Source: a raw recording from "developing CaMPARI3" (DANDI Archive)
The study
CaMPARI is a fluorescent calcium sensor that violet light converts permanently from green to red while calcium is high. It also dims reversibly on binding calcium, so it can follow activity live, with the opposite sign to GCaMP. The authors expressed CaMPARI1 and candidate variants in mice with viral vectors and compared them in living visual cortex.

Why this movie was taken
It is one of many such recordings, made to compare variants. Mouse phpV15-2 (P60) expresses CaMPARI1 variant 15 after retro-orbital injection of a PHP.N-capsid virus. Two-photon imaging at 950 nm, 140 µm deep by the recording's name, during visual stimulation whose type and timing are not stored. Left: fluorescence. Right: same area, fall below each pixel's 85th percentile in this clip, in noise units, 1 (black) to 10 (white); dimming is white. The clip runs 0 to 59.6 s in 150 frames, each averaging 12 raw frames (0.4 s), smoothed in time and space. It is a crop of the field, placed using the authors' traces, so not a random sample. Motion and bleaching are uncorrected; movement, bleaching, stray light or vessel shadows can change brightness, and flickering mottle on the right is noise. Scale not recorded; orientation may be rotated or mirrored.

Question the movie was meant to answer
Does this variant's fluorescence change during visual stimulation, and if so where, when and for how long?

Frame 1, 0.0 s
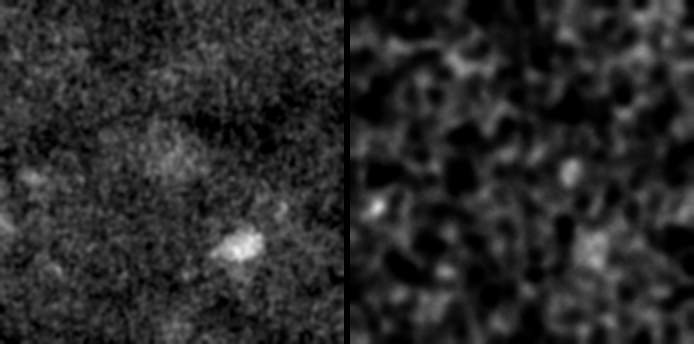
At 140 µm down in mouse visual cortex, probably upper layer 2/3, neurons carry CaMPARI1 variant 15 in a felt of dendrites and axons. Visual input reaches these cells by synapses; when a neuron fires, voltage-gated channels admit calcium, the sensor binds it and dims, and brightness returns as pumps and exchangers clear the calcium. A response should therefore appear as a fall in fluorescence confined to one cell's outline, outlasting the spikes because clearance and unbinding are slower. Violet light would make the permanent conversion, but here the reversible dimming is what is followed, and the stimulus times are unknown.

At this moment one compact cell body stands out for its sensor signal, with a fainter, diffuse structure, probably an out-of-focus cell, nearer the middle of the field. The dark band beside that structure may be a vessel shadow. The dimming map shows a moderate, soma-sized patch matching the bright cell, so its sensor is somewhat below its own upper level. That could mean calcium is already modestly raised, but one frame cannot separate this from a small shift or ordinary fluctuation against the 85th-percentile reference. The other spots have no clear cell under them and resemble noise, so no cell can yet be called active.

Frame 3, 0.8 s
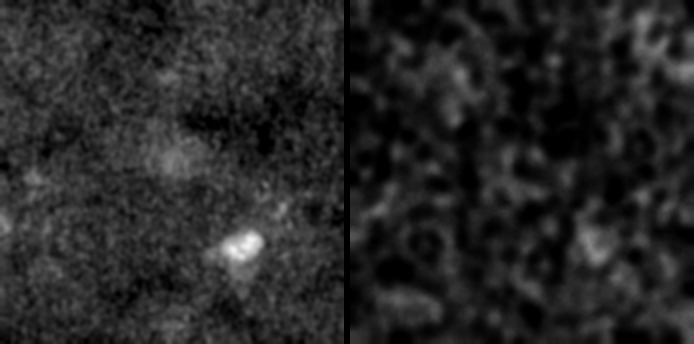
The bright neuron starts the clip dimmed, and no new calcium rise appears in it or in any other cell. The dimming patch still fills its whole soma at 0.8 s and weakens only slightly, while the cell body brightens a little. The soma stands about a sixth to a fifth less bright above its surroundings than this cell's upper level, so calcium may still be raised from firing before the clip began. Pumps and exchangers clearing that load could produce the slow brightening, but so could drift, and the change over these 0.8 s is barely larger than the flicker.

The isolated spots seen at the start have weakened while the cell's patch remains, which supports reading those spots as noise and the patch as belonging to the cell. A dimming that covers the soma evenly is what raised calcium would give, because calcium spreads through a cell body in well under a second. A small focal shift could also lower the whole soma. With no earlier frames to show a fall, this could be the tail of a response or a poorly focused start, and it cannot be tied to vision.

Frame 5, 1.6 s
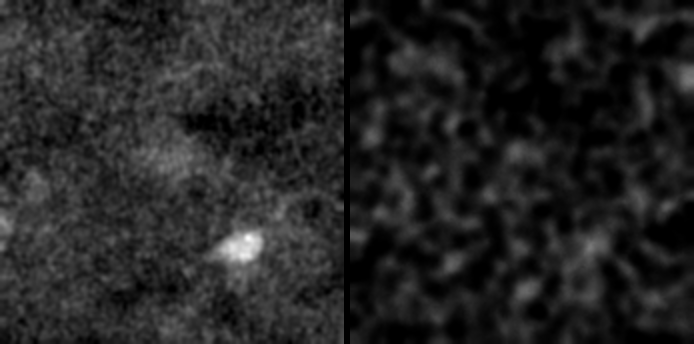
The bright neuron is still dimmed, but its sensor begins to brighten. The dimming fills the soma at 1.2 s and weakens by 1.6 s, when it still covers the cell and exceeds any equally large patch elsewhere, so the cell has not yet reached its upper level. Calcium extrusion after firing that preceded the clip would do this, with the sensor brightening as it releases calcium. The soma's outline also changes a little, its lower lobe fainter and its tapered side clearer, so a small shift in focus may contribute. Because the start of the dimming was not recorded, a response ending is possible but not established.

The diffuse cell nearer the middle shows no matching change. A patch at the field edge near the dark band lasts through the interval, but no clear cell lies beneath it, and temporal smoothing makes noise persist too. No cell shows the onset of a response.

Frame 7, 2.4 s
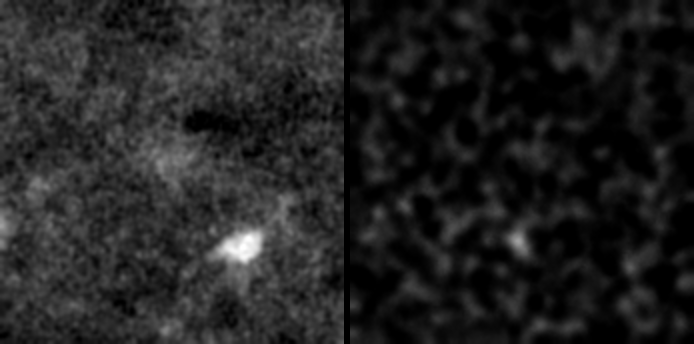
The bright neuron now brightens clearly and reaches its upper fluorescence level, so its calcium is probably near rest. The dimming over its soma falls to about half the cell's area at 2.0 s and is absent at 2.4 s. In 0.8 s the soma gains roughly 15% in its brightness above the surrounding neuropil, while the neuropil itself brightens by about 1%. Sensor unbinding as calcium is pumped out would look like this, completing recovery from activity before the clip. The cell's processes brighten a little too, and a faint one near the soma becomes clearer, which fits calcium clearing throughout the cell but also a focal shift, so the cause stays open.

One small spot of dimming strengthens in the neuropil beyond the soma's tapered end. A calcium rise in a dendrite or axon there is possible, but no labelled structure is resolved beneath it, and smoothed noise can last this long. The patch at the field edge has faded, which favours noise there too. The diffuse cell stays fairly steady, and no cell body yet shows the onset of a response.

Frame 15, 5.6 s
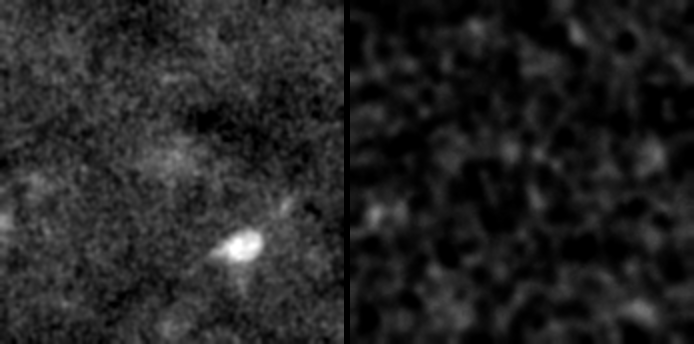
The bright neuron stays quiet. Its soma holds its upper fluorescence level throughout these three seconds, with no dimming patch over it, so calcium is probably at rest, with influx and extrusion in balance. Any firing was too sparse to bind enough sensor to show. The process beyond the soma's rounded end and a short one beneath it look crisper by 5.6 s. Because sensor brightening from falling calcium would not sharpen their outlines, a slight focal shift is more likely.

The neuropil spot from 2.4 s is gone by 3.6 s, which favours noise. A weak dimming patch near the field edge, beside a small faint structure, persists from 3.6 to 5.6 s but keeps changing shape. A calcium rise in a neurite there is possible, though shifting tissue or smoothed noise fits better. The diffuse cell looks slightly fainter at the end, but the mottle over it is scattered and does not fill its outline. No visual response is evident yet.

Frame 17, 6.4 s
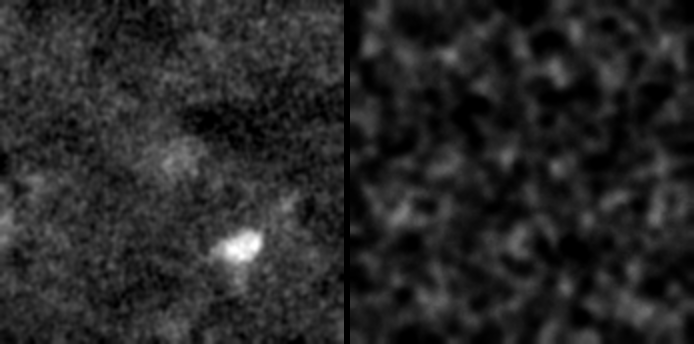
The bright neuron is still at rest as far as the sensor can report. Its soma stays almost free of dimming through 6.4 s, so calcium entry has not outpaced extrusion enough to dim the sensor detectably; a few isolated spikes could still go unseen.

The surrounding neuropil behaves differently. Its brightness falls by between 1 and 2% across the whole field at once, which is why the mottle strengthens almost everywhere while sparing the soma. Synchronous calcium entry into the many axons and dendrites of the neuropil could do this, but so could a change in blood flow, which absorbs light, or a slight shift in focus. The cell's thin taper and the branch beyond its rounded end look a little fainter and softer at 6.4 s than at 6.0 s. Dendritic calcium could dim them while sparing the soma, but the weak streak of dimming lies beside the branch rather than along it, so focus is more likely there.

The patch near the field edge persists but keeps changing shape, and the small spots over the diffuse cell never fill its outline. Neither is convincing as a cell's response.

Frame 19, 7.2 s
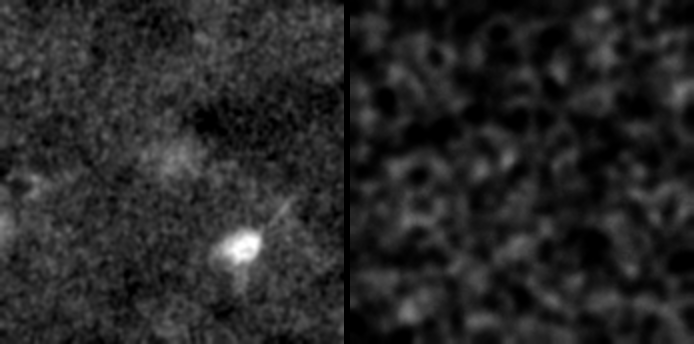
The bright neuron remains at rest by this sensor. Its soma stays near its upper fluorescence level with no dimming over it through 7.2 s, so calcium is probably still low, with no burst of firing large enough to detect.

The process beyond its rounded end, blurred at 6.4 and 6.8 s, is a crisp thin line again at 7.2 s. The soma changes too: its tapered side becomes blunter and a slightly darker spot appears inside it, perhaps the nucleus if this variant is kept out of it. Falling calcium could brighten a neurite but would not sharpen or reshape the cell, so this supports the earlier reading of tissue moving through focus, perhaps with breathing or body movement.

A dimming patch in the neuropil beyond the tapered side strengthens at 6.8 s, then weakens and stretches out by 7.2 s, with no resolved structure beneath it. A small spot persists at the flank of the diffuse cell without filling its outline. Neither is a convincing visual response.

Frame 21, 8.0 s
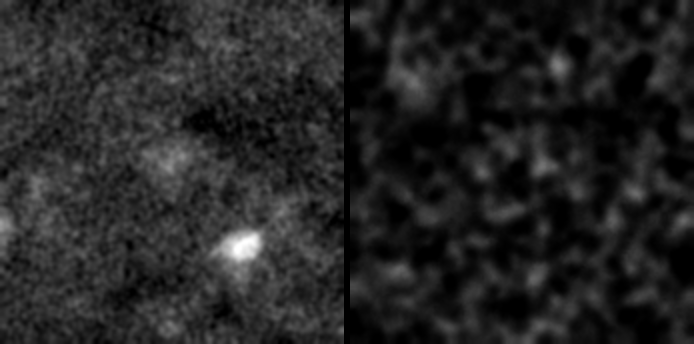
The bright neuron dims slightly, though not enough to call a calcium rise. Its soma loses about 7% of its brightness above the surrounding neuropil between 7.2 and 8.0 s, and a weak dimming patch spreads over about half of it, no stronger than the mottle elsewhere. A few spikes could admit that much calcium.

A focal shift fits at least as well. The process beyond the rounded end blurs at 7.6 s and is only a diffuse smear by 8.0 s, the soma's tapered side sharpens again, the darker spot inside it is lost, and a small structure near the far edge blurs too. Separate structures changing shape together suggest tissue moving through focus. The internal spot's quick loss also leaves its reading as a nucleus unproven. The surrounding neuropil, in contrast, has begun to brighten again after its shared dip at about 6.8 s.

The neuropil patch beyond the tapered side has gone, favouring noise. Spots of dimming at the flank of the diffuse cell, and elsewhere in the neuropil, outline no cell. There is still no convincing response in a single cell.

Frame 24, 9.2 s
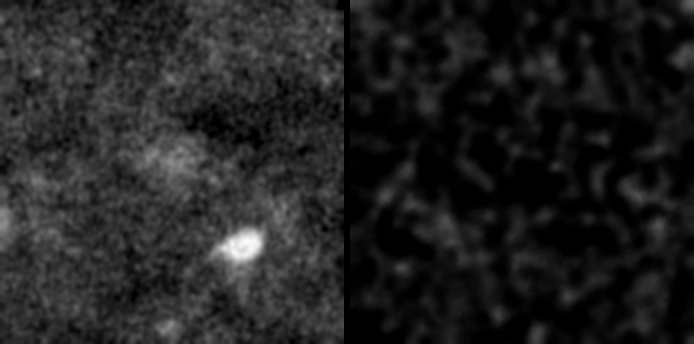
The bright neuron regains its upper fluorescence level, so its calcium is probably low. The faint dimming over its soma at 8.0 s shrinks at 8.4 s and is gone by 9.2 s, as the cell body brightens and looks slightly larger and more even. Calcium clearance after a few spikes could do this, but a return of focus would look the same.

A darker spot ringed by brighter signal reappears inside the soma at 9.2 s, as at 7.2 s. Its return makes a nucleus holding less sensor somewhat more plausible, with the focal plane now cutting nearer the cell's middle. The small structure near the far edge also becomes more compact, which fits a focal shift better than calcium change in each structure.

The diffuse cell brightens and the dimming spots around it fade by 8.8 to 9.2 s, as the neuropil across the whole field recovers from its dip near 6.8 s. A shared process, whether falling neuropil calcium, blood flow or focus, explains this better than clearance in that one cell. One neuropil patch persists while changing shape, with no clear neurite beneath it. No single-cell response is evident yet.

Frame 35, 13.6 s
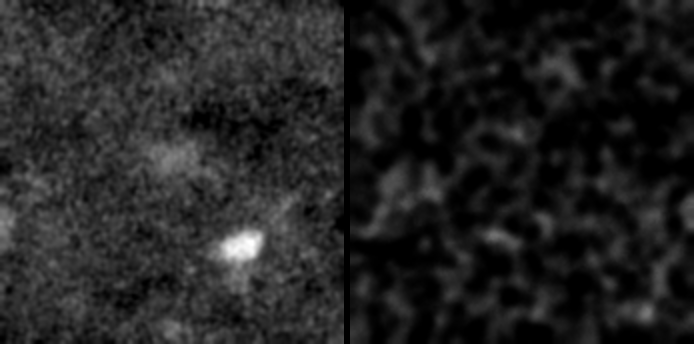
The bright neuron dims a little near the end of this interval but shows no strong calcium rise. From 11.6 to 13.2 s its soma loses roughly a tenth of its brightness above the surrounding neuropil. The dimming is a compact spot over part of the cell, strongest at 12.8 s, that spreads into weaker mottle by 13.6 s without the soma brightening fully again. A small burst of spikes is possible. However, calcium should spread through the soma rather than hold one part of it, and the taper shortens and the opposite process sharpens at the same time, so tissue movement probably contributes.

The diffuse cell briefly looks ring-like at 10.0 s, then blurs again. This hints at a soma with a sensor-poor nucleus drifting through focus, but is near the noise.

The neuropil is bright from about 10 to 12.4 s and then dims across the whole field together, still falling at 13.6 s, the second such dip after the one near 6.8 s. Shared synaptic activity, a change in blood flow or focus could each do this. The strongest patch, near the field edge where a small faint structure has faded, is irregular and part of this wider fall. No single-cell response is established yet.

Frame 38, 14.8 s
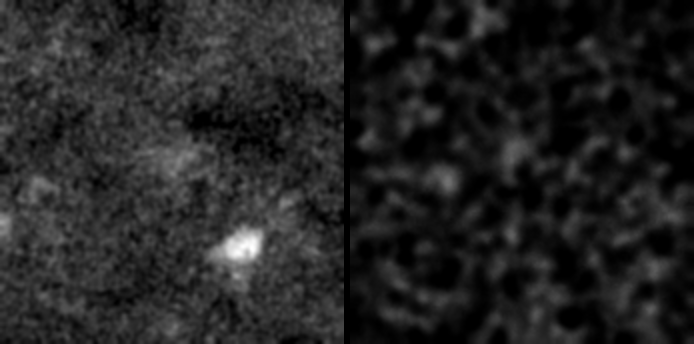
The neuropil completes a second shared dip, with its brightness lowest near 14.2 s across the whole field, about 7.5 s after the first. Synchronous calcium entry into axons and dendrites, a blood-flow change or a focal shift could each lower it. The bright neuron remains slightly below its upper level through 14.8 s, but the weak dimming over its soma is no stronger than the mottle around it. Any calcium entry of its own is still too small to separate from the shared change.

The small faint structure near the field edge, lost at 13.6 s, becomes visible again by 14.4 to 14.8 s as the dimming over it breaks up. A neurite or small cell clearing calcium would brighten this way. But the bright soma's taper lengthens and sharpens over the same interval, so tissue returning to an earlier focal plane explains both more simply. What remains of that dimming is a compact spot to one side, with no clear structure beneath it.

The diffuse cell looks slightly fainter, and by 14.8 s a small dimming spot lies over part of it. This could be the start of a calcium rise there, but it is no stronger than spots elsewhere and does not fill the cell. No single-cell response is established.

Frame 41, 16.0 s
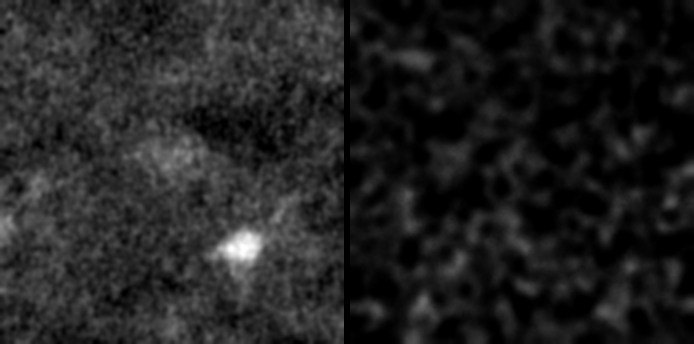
The possible calcium rise in the diffuse cell does not develop. The dimming spot over it persists at 15.2 s, then thins and is nearly lost by 16.0 s, while the cell looks slightly brighter and broader. A small calcium load being pumped out could look like this. But the compact spot beside it, with no clear structure beneath, breaks up over the same second, so smoothed noise or a focal shift is the better reading.

The bright neuron remains at rest by this sensor, its soma near its upper level with no cell-shaped dimming. The process beneath it lengthens and the one beyond its rounded end becomes a thin streak by 16.0 s, while its taper shortens and the small structure near the field edge blurs. Calcium would not sharpen some neurites while blurring other structures, so the tissue is probably moving through focus again. No visual response is established.

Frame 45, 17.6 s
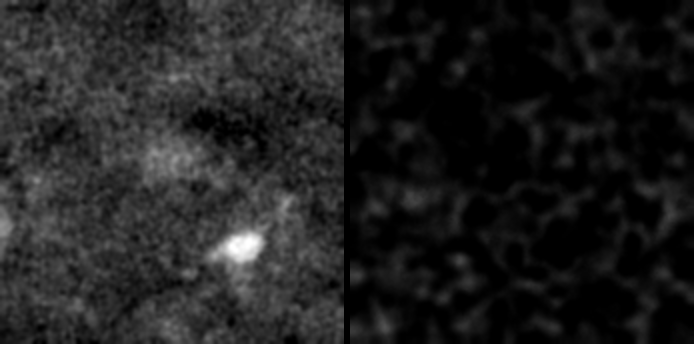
The bright neuron returns close to its upper fluorescence level by 17.6 s, after a faint dip. Weak dimming overlaps the lower part of its soma from 16.4 to 17.2 s, then clears by 17.6 s as the cell body brightens by a few percent. Little of its sensor is then likely to be calcium-bound. A small calcium load in the soma and the short process beneath it, later pumped out, is possible, but the crescent changes shape and never follows the process. The neurite beyond the rounded end also narrows to a crisp streak as the taper lengthens, so shifting tissue may explain it better.

The diffuse cell clears of dimming too, along with most of the neuropil. This follows the neuropil's shared dip near 14 s, so it may be the recovery phase of that dip: calcium leaving many axons and dendrites at once, or blood flow returning to baseline. A focal change remains possible. No single-cell response is evident.

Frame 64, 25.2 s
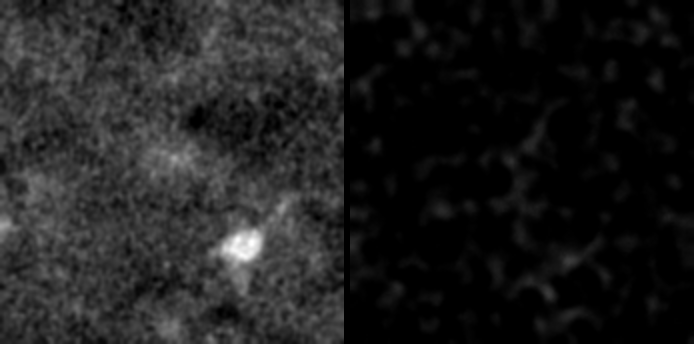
The bright neuron dims across most of its soma near 22.8 s and largely recovers by 25.2 s. After sitting at its upper level at 18.4 s, it loses roughly a seventh of its brightness above the surrounding neuropil, and weak dimming covers nearly the whole cell body. A small burst of firing could do this. But the neuropil falls across the whole field at the same time, lowest near 22.0 s, so most of the soma's fall may be shared. The soma also takes on a darker centre at 22.8 and 25.2 s, which adds support for a sensor-poor nucleus coming into focus, and its loss of central signal could itself register as dimming.

This is the third dip shared by the neuropil, after those near 6.8 and 14.2 s. The nearly regular spacing of 7 to 8 s suggests a paced drive, such as a repeating visual stimulus acting through synaptic calcium or blood flow. Random focal drift would be less regular.

The process beyond the rounded end now joins the soma as a clear line, probably one of its dendrites. A stronger patch at 21.6 s lies beyond the diffuse cell, not over it, and is gone by 22.8 s.

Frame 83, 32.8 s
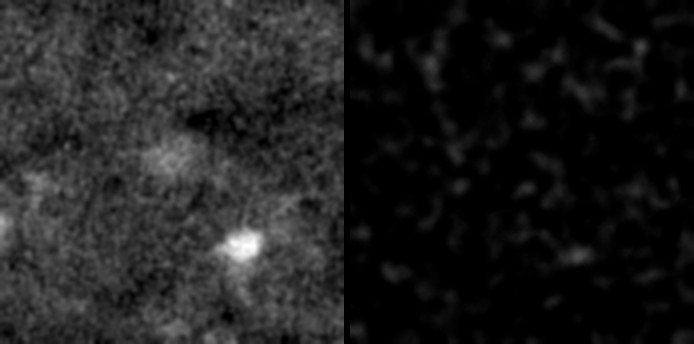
The bright neuron begins to dim on its own. Its soma loses roughly a tenth of its brightness above the surrounding neuropil between 26.8 and 28.4 s while the neuropil holds steady, and it stays lower, with partial recoveries, through 32.8 s. Dimming covers about half the cell body around 28.4 s, weakens at 30.4 s, covers most of it at 31.6 s, and by 32.8 s is concentrated toward its tapered edge. It is faint, yet stronger than any equally large patch elsewhere for much of this time. Repeated small bouts of firing, each partly cleared by pumps and exchangers, would do this. The peak at 31.6 s coincides with another dip shared by the whole neuropil, so only the steadier part belongs clearly to this cell.

Focus may still contribute, since the taper shortens and the probable dendrite, crisp at 26.4 and 28.8 s, is blurred at 30.4 s. Dendritic calcium could lower its signal, but focus loss explains the blurring better.

The diffuse cell ends rounder and slightly clearer, with little dimming over it. This is suggestive of raised calcium in one neuron, not yet proof of a visual response.

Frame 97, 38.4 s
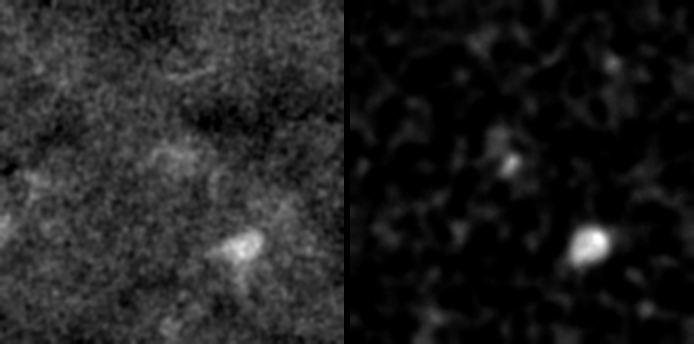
The bright neuron now shows a convincing calcium rise, built in two steps. By 33.6 to 34.8 s a weak dimming already covers most of its soma, far above any equally large patch elsewhere. From 35.2 s it deepens steeply and fills the cell body by about 36.4 s, strongest at 37.6 s. The soma then stands about 37% less bright above its surroundings than its upper level, while the neuropil beside it changes by only about 1%. Repeated spikes probably opened voltage-gated channels faster than pumps and exchangers could clear the calcium, so bound sensor accumulated over about 2.5 s.

The soma keeps its place, taper and lower process as it fades, so sideways movement cannot explain this. A thin neurite beyond the dark band becomes visible, however, so some focal shift may contribute. The dimming is slightly weaker at 38.4 s, perhaps the start of recovery.

A spot near the probable dendrite at 36.4 s is brief. Dimming over the diffuse cell from 35.6 s spreads over about half its outline, with a stronger spot by 38.4 s. It could be a weak calcium rise, but the whole neuropil also dims after 35.2 s. Without stimulus times, visual drive remains a guess.

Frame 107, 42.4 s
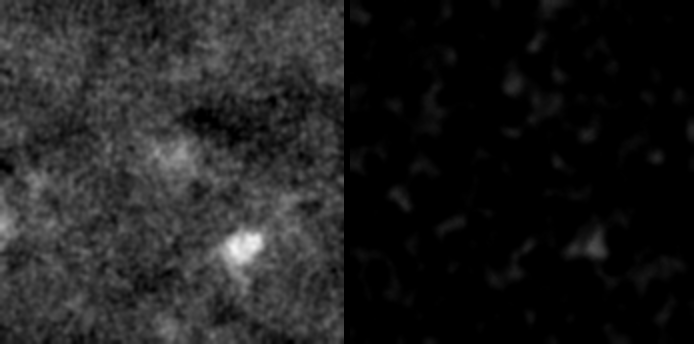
The bright neuron's calcium signal holds, then recovers gradually. Dimming fills its soma through 40.4 s, with little change in depth after 37.2 s, so the weakening at 38.4 s was not the start of recovery. From 40.4 s the cell body brightens steadily: at 41.2 s dimming still covers nearly all of it, and at 42.4 s a weaker patch remains as the soma regains the level it had just before the steep fall, still short of its upper level. A hold of about 3 s suggests firing kept calcium entering, then slackened, letting pumps and exchangers win. The recovery is no faster than the onset, which fits a sensor that releases calcium slowly; purified CaMPARI1 unbinds with a time constant of about 3.4 s (PMC6202339), though this variant may differ.

This reversal in a cell that stays in place strengthens the calcium reading. Some movement contributes: the taper shortens and the probable dendrite sharpens at 41.2 s, and by 42.4 s the whole neuropil is brightening.

The dimming over the diffuse cell peaks at 38.8 s over about two-thirds of its outline and is gone by 40.0 s. The cell's fall there is no larger than near 14.8 s, so only one cell responds convincingly. Whether vision drove it remains unknown.

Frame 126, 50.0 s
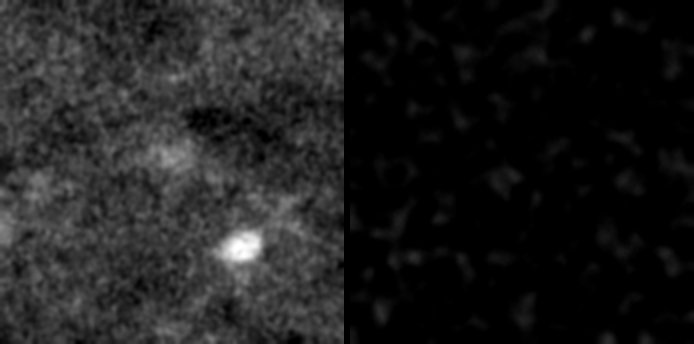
The bright neuron finishes recovering and then dims slightly again, well short of its earlier transient. The remnant over its soma at 42.4 s is gone by 43.6 s, and the cell body peaks in brightness at 44.8 s. Pumps and exchangers have probably brought calcium back near baseline. Because the signal returned, the earlier dimming was reversible, unlike bleaching or the permanent conversion.

The whole neuropil brightens too, and the dimming map is almost empty at 43.6 and 44.8 s, so a shared change helped finish the recovery. The neuropil then falls together to a low near 47.6 to 48.4 s, and the soma falls with it, losing a little over a tenth of its brightness above the surroundings before partly regaining it by 50.0 s. No strong, cell-shaped patch forms, so this is probably the shared dip rather than new firing. Such dips have come every 7 to 10 s since the first near 6.8 s, as a repeating stimulus might produce through neuropil calcium or blood flow.

The probable dendrite sharpens and blurs again, so tissue is still moving through focus. The diffuse cell shows only scattered spots. No second transient like the earlier one appears.

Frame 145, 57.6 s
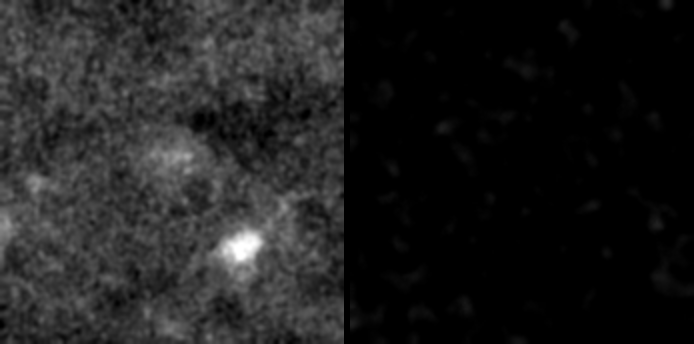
The bright neuron shows one brief, shared dip and no second transient through 57.6 s. Its soma is at its brightest at 52.8 s, then falls within about 1.6 s, losing about an eighth of its brightness above the surrounding neuropil. Weak dimming covers some two-thirds of it at 54.4 to 55.2 s and is gone by 56.4 s. A short burst of spikes, quickly cleared by pumps and exchangers, could contribute. However, the neuropil and the diffuse cell fall at the same moment, and the soma's fall keeps the same proportion to the neuropil's as in most earlier shared dips. The transient at 35 to 43 s was about twice as large relative to the neuropil.

The timing continues the near-regular series of dips, spaced mostly 7 to 8 s apart. A repeating visual stimulus could pace them through calcium in axons and dendrites, or through blood flow.

The probable dendrite sharpens at 53.6 s and blurs by 55.2 s, while the small structure near the far edge changes shape too, so focus also moves.

So far this variant has reported one clear, reversible transient in one neuron. Without stimulus times or a repeat, that event could be visually driven or spontaneous.

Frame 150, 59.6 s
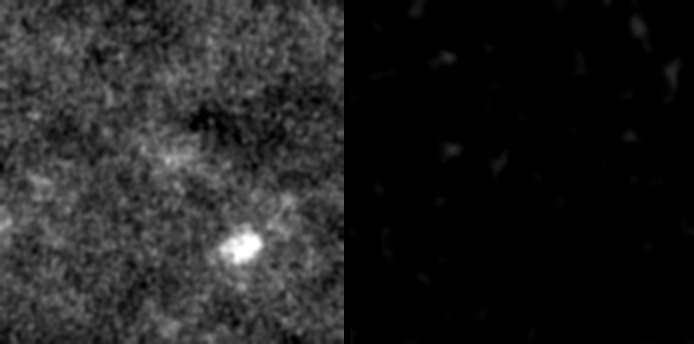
The bright neuron ends the clip at rest. Its soma stays near its upper fluorescence level with no dimming over it through 59.6 s, so calcium is probably being held low and any firing is too sparse to detect. The weak dip at 54.4 s led to nothing. Its probable dendrite, a clear line at 58.0 s, blurs by 58.8 s while the soma stays bright, again fitting tissue moving through focus. The neuropil brightens steadily to the last frame, as it has between earlier dips. The diffuse cell keeps its signal, and the small spots near it at 59.6 s do not fill it; that frame is also grainier, probably because smoothing has fewer frames to average at the clip's end.

Within this clip, variant 15 dimmed strongly in one neuron from about 35 to 43 s, after weaker dimming that began near 27 s, then recovered without another such transient for some 16 s. This shows that the sensor can probably report a calcium rise live and reversibly. A single event, in a crop chosen from activity traces and without stimulus times, cannot show that vision caused it. The repeated neuropil dips are the better candidate for a stimulus-paced signal, but blood flow could produce them too.

